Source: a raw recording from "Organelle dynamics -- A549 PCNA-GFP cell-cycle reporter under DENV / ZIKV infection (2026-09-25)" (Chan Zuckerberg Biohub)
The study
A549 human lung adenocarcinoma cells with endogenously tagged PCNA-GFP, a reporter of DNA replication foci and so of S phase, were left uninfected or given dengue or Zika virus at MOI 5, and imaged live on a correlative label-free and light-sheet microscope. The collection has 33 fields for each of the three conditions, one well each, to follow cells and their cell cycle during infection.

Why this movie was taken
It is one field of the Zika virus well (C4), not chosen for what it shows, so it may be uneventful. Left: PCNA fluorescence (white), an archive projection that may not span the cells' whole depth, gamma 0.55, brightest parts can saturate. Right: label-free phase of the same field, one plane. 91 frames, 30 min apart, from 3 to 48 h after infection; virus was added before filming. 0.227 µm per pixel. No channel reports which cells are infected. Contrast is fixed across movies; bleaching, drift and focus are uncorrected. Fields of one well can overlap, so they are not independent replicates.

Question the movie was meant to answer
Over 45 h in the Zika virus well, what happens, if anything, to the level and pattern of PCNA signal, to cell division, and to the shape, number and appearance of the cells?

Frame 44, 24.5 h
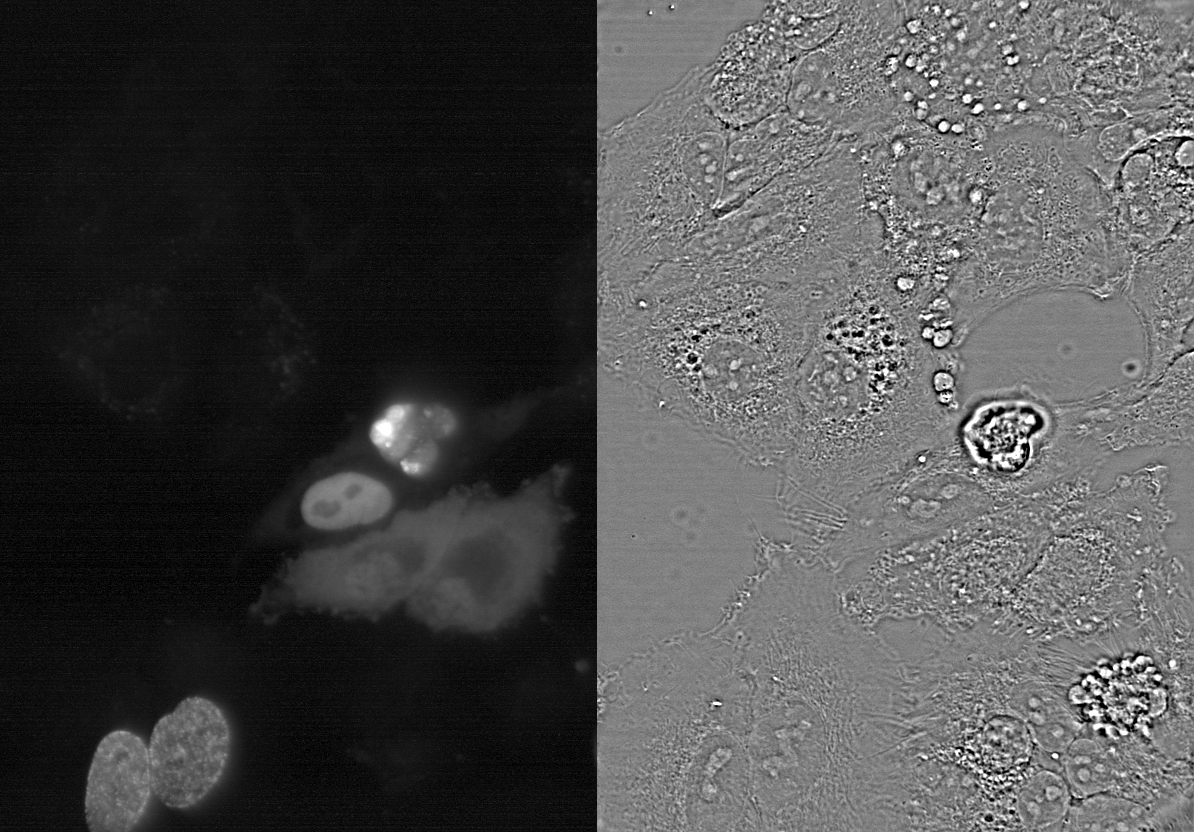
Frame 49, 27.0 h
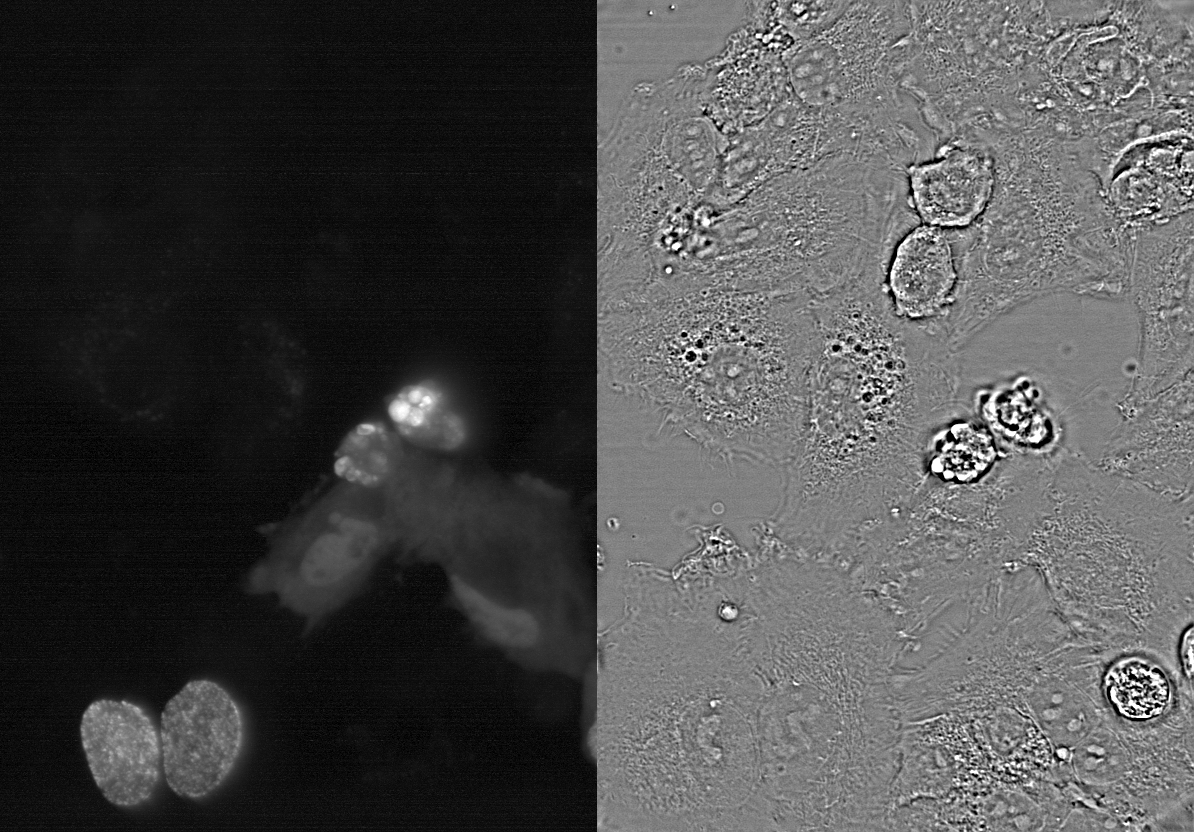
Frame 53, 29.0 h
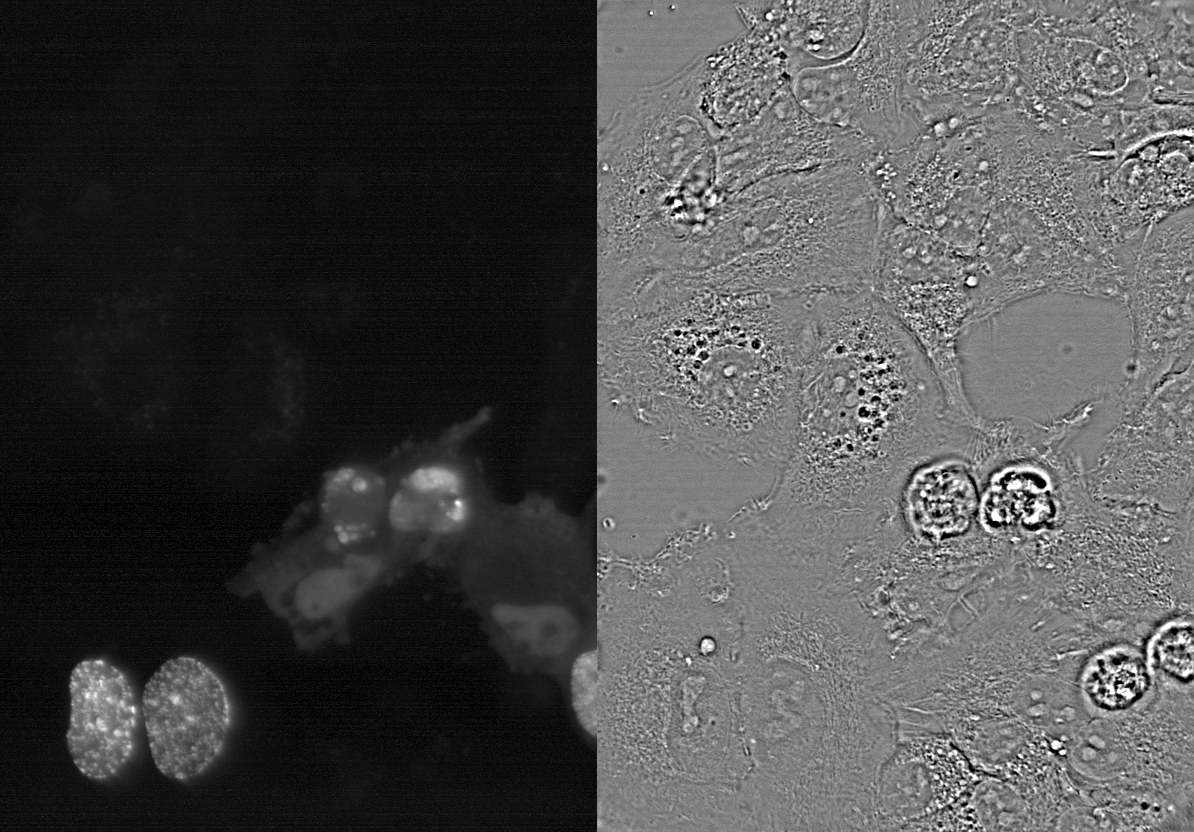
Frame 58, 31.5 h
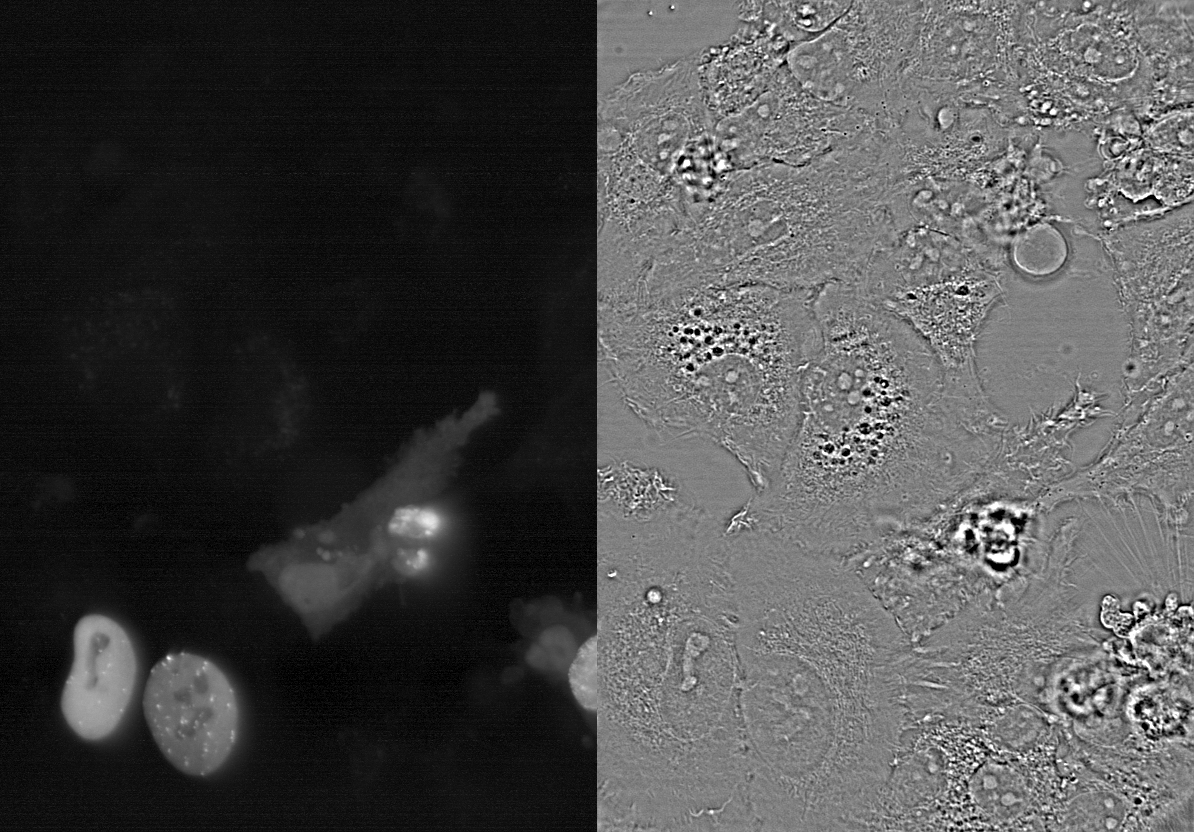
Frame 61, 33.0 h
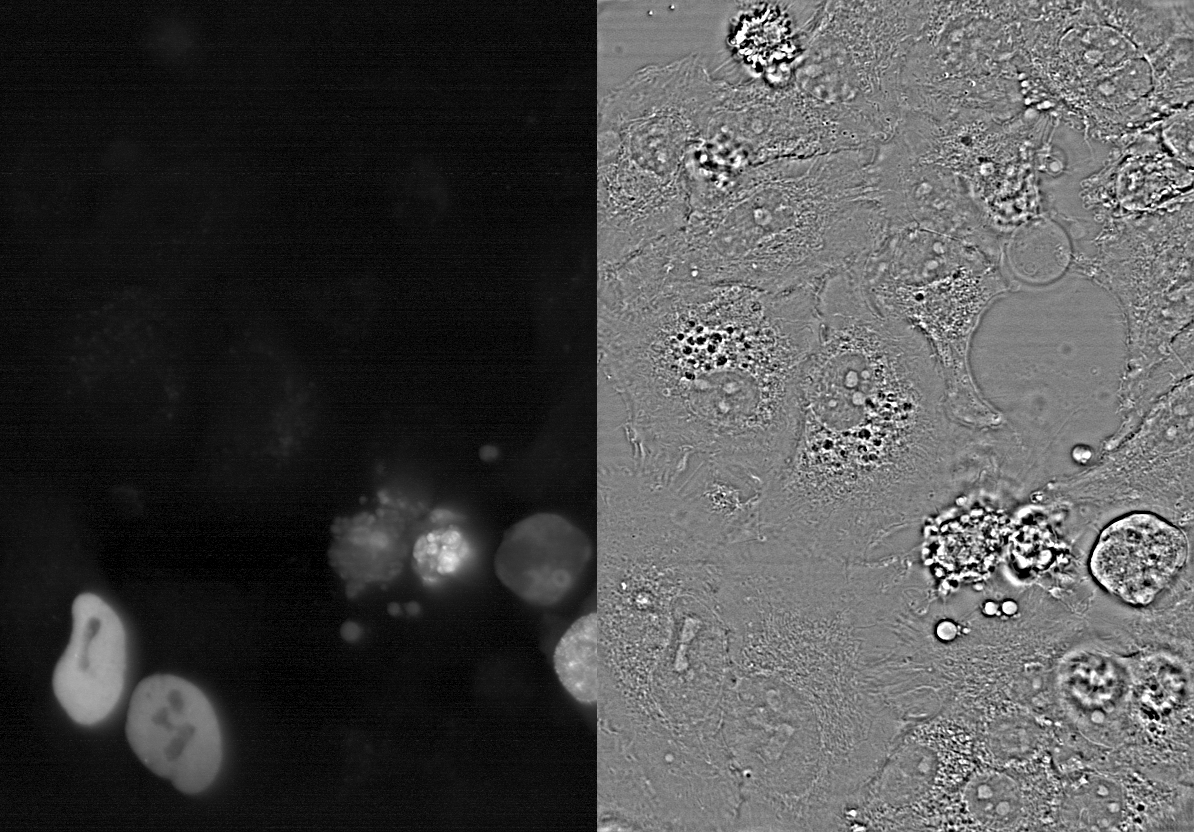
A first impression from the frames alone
Rounded PCNA-excluding area beside the nucleus after mitosis bends the nucleus into a crescent. Frames: from 24.5 h the right daughter holds a rounded area dimmer in PCNA than its cytoplasm. Its nucleus is pressed into a crescent at the edge by 26-27 h. The same arrangement returns in an unrelated family from 37 h, and that crescent nucleus lasts to 48 h. Earlier notes: daughters of three uninfected divisions examined showed none. Established: flaviviruses gather remodelled ER beside the nucleus. Inference: this may be a viral replication compartment, seen in negative because it excludes a soluble protein and stiff enough to deform the nucleus. It becomes visible when mitosis floods the cytoplasm with PCNA-GFP. A vacuole, an aggregate or a thin region of the cell could look the same.

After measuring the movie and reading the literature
Dim zone dents nuclei in Zika-well daughter cells
In the Zika-treated well, a few newly divided cells hold a rounded patch beside the nucleus with less of the glowing protein and a nucleus bent around it, much like the published Zika virus factory, although a similar but usually smaller patch also appears in uninfected cells and infection was not labelled.

Not tested, and not testable here: whether these cells are infected, whether the dim area holds viral RNA or ER, and whether it pushes the nucleus. Within that limit, the observation stands and its cause stays open.

When an A549 cell divides, PCNA-GFP fills the whole cell, so for some hours the cytoplasm shows anything that excludes soluble protein. The first reader saw a rounded dim area with a bent nucleus in two unrelated daughters. Both are there: 2 of 6 labelled daughters in this movie. In the first, intensity falls to 0.62-0.79 of the rim over 40-107 µm² and the nucleus becomes a crescent within about two hours. In the second (0.77-0.79, cut by the image edge) the crescent lasts to 48 h. Phase shows granular content and, in family 2, a sharp border, against a fluid vacuole.

Corrections. Mitosis reveals rather than makes it: mother 2 already had a kidney-shaped nucleus and mother 1 a dim area, weak by the stricter test. The left sister of family 1 has a smaller dim area. And uninfected daughters are not free of it: 2 of 6 control divisions measure 0.67-0.91 over 8-35 µm², a third shows it by eye, and some of those nuclei are bar- or bean-shaped. Depth does not separate the wells.

What may separate them is size and the smooth crescent: 3 of 7 Zika-well divisions against 0 of 6 uninfected. Scoring was not blind, p is about 0.12, and there is one well per condition. Field 0337 looks convincing but largely fails the hole test; field 0243 is partial. The dengue field had no examined division.

Artefacts: gamma was undone before measuring, and these levels are below saturation. The projection may not span the cell, so it could create or exaggerate dimness and sister differences. It would not readily produce the matching border in the separate phase plane or the bent nucleus.

Best explanation, about 0.65: the Zika replication compartment. Main rival, 0.27: an enlarged ordinary centrosomal organelle cluster or aggresome.

The phenomenon is known. PMC8699624 describes concave, bean-shaped nuclei beside the Zika viroplasm, PMC13288479 one-sided clustering in A549, PMC10754076 a compatible size range. The record does not mention it. What remains new is only the negative view after mitosis and a possible unequal split between sisters, which two pairs and an unresolved metaphase cannot establish. A live ER marker with PCNA, blind scoring of many divisions and replicate wells would decide.

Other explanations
1) Ordinary centrosomal organelle cluster (Golgi, ER, mitochondria, lysosomes), enlarged by stress, or a non-viral aggresome: 0.27. For: uninfected daughters show it at equal depth, some with flattened nuclei. Against: full size and smooth crescent not seen in 6 control divisions. It overlaps biologically with the main reading, since flavivirus clusters in A549 are reported to have aggresome features.
2) Thin region or projection not spanning the depth: 0.05 as the whole explanation, likely a contributor to contrast. Against: enclosed by brighter cytoplasm and matched by a phase border.
3) Fluid vacuole: 0.02. Against: granular phase content, 20-40% signal loss only.
4) Nucleus bent by neighbours or ordinary post-mitotic shape, unrelated to the dim area: about 0.01 for the smooth crescents fitted to the area, more plausible for the weak cases.
Nuclear solidity does not discriminate: it falls with time in every well, controls included.

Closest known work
Nearest: PMC8699624 (opened by passages). In Zika-infected SNB19 cells the ER condenses into a toroidal or spherical viroplasm (79% of infected cells at 24 h) and 'the nucleus is typically distorted into a concave bean-like shape adjacent to the viroplasm'; the few mitoses seen looked normal. Same: arrangement and timing. Differs: stained markers, other cell line, passages read do not follow it through division.
PMC13288479 (opened by passages): West Nile and Zika replication vesicles cluster on one side of the nucleus at the MTOC in A549, with aggresome features. Same cell line; passages read give no crescent nucleus or division.
PMC10754076 (opened by passages): live ER imaging; main compartments 50-300 µm²; splitting of compartments rarely seen, which is not cell mitosis.
PMC13517270 (opened by passages): NS3-driven similar structure at the nuclear periphery.
PMC5915449 (not opened; search extract): perinuclear Zika factory in Vero cells.
Left as new: only the view in negative through PCNA-GFP after mitosis, and a possible unequal split between sisters, both unproven.

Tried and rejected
Automated basin detector in six movies: tracks of at least 4 frames 3, 7, 3 in Zika-well movies, 0, 0 in controls, 1 in dengue; many are cell edges, gaps or nucleoli and movies differ in labelled cells, so not used as frequencies. Nuclear solidity by movie: falls in controls too, one control (0045) falling most, partly through merged objects. Hand ROIs: two of five gave ratios above 1 because the reference lay on thin cell edge; kept as unreliable, including the mother value. Ray-based ratio: contaminated by the nucleus and crashed partway. Floor/saddle test: finds family 1 and 2, but largely fails for field 0337 and gives 0.95 for another 0337 daughter; control values of 0.00, 0.04 and 0.39 are taken as intercellular gaps, and 0.71 (0104 frame 15, 8 µm²) is uncertain.

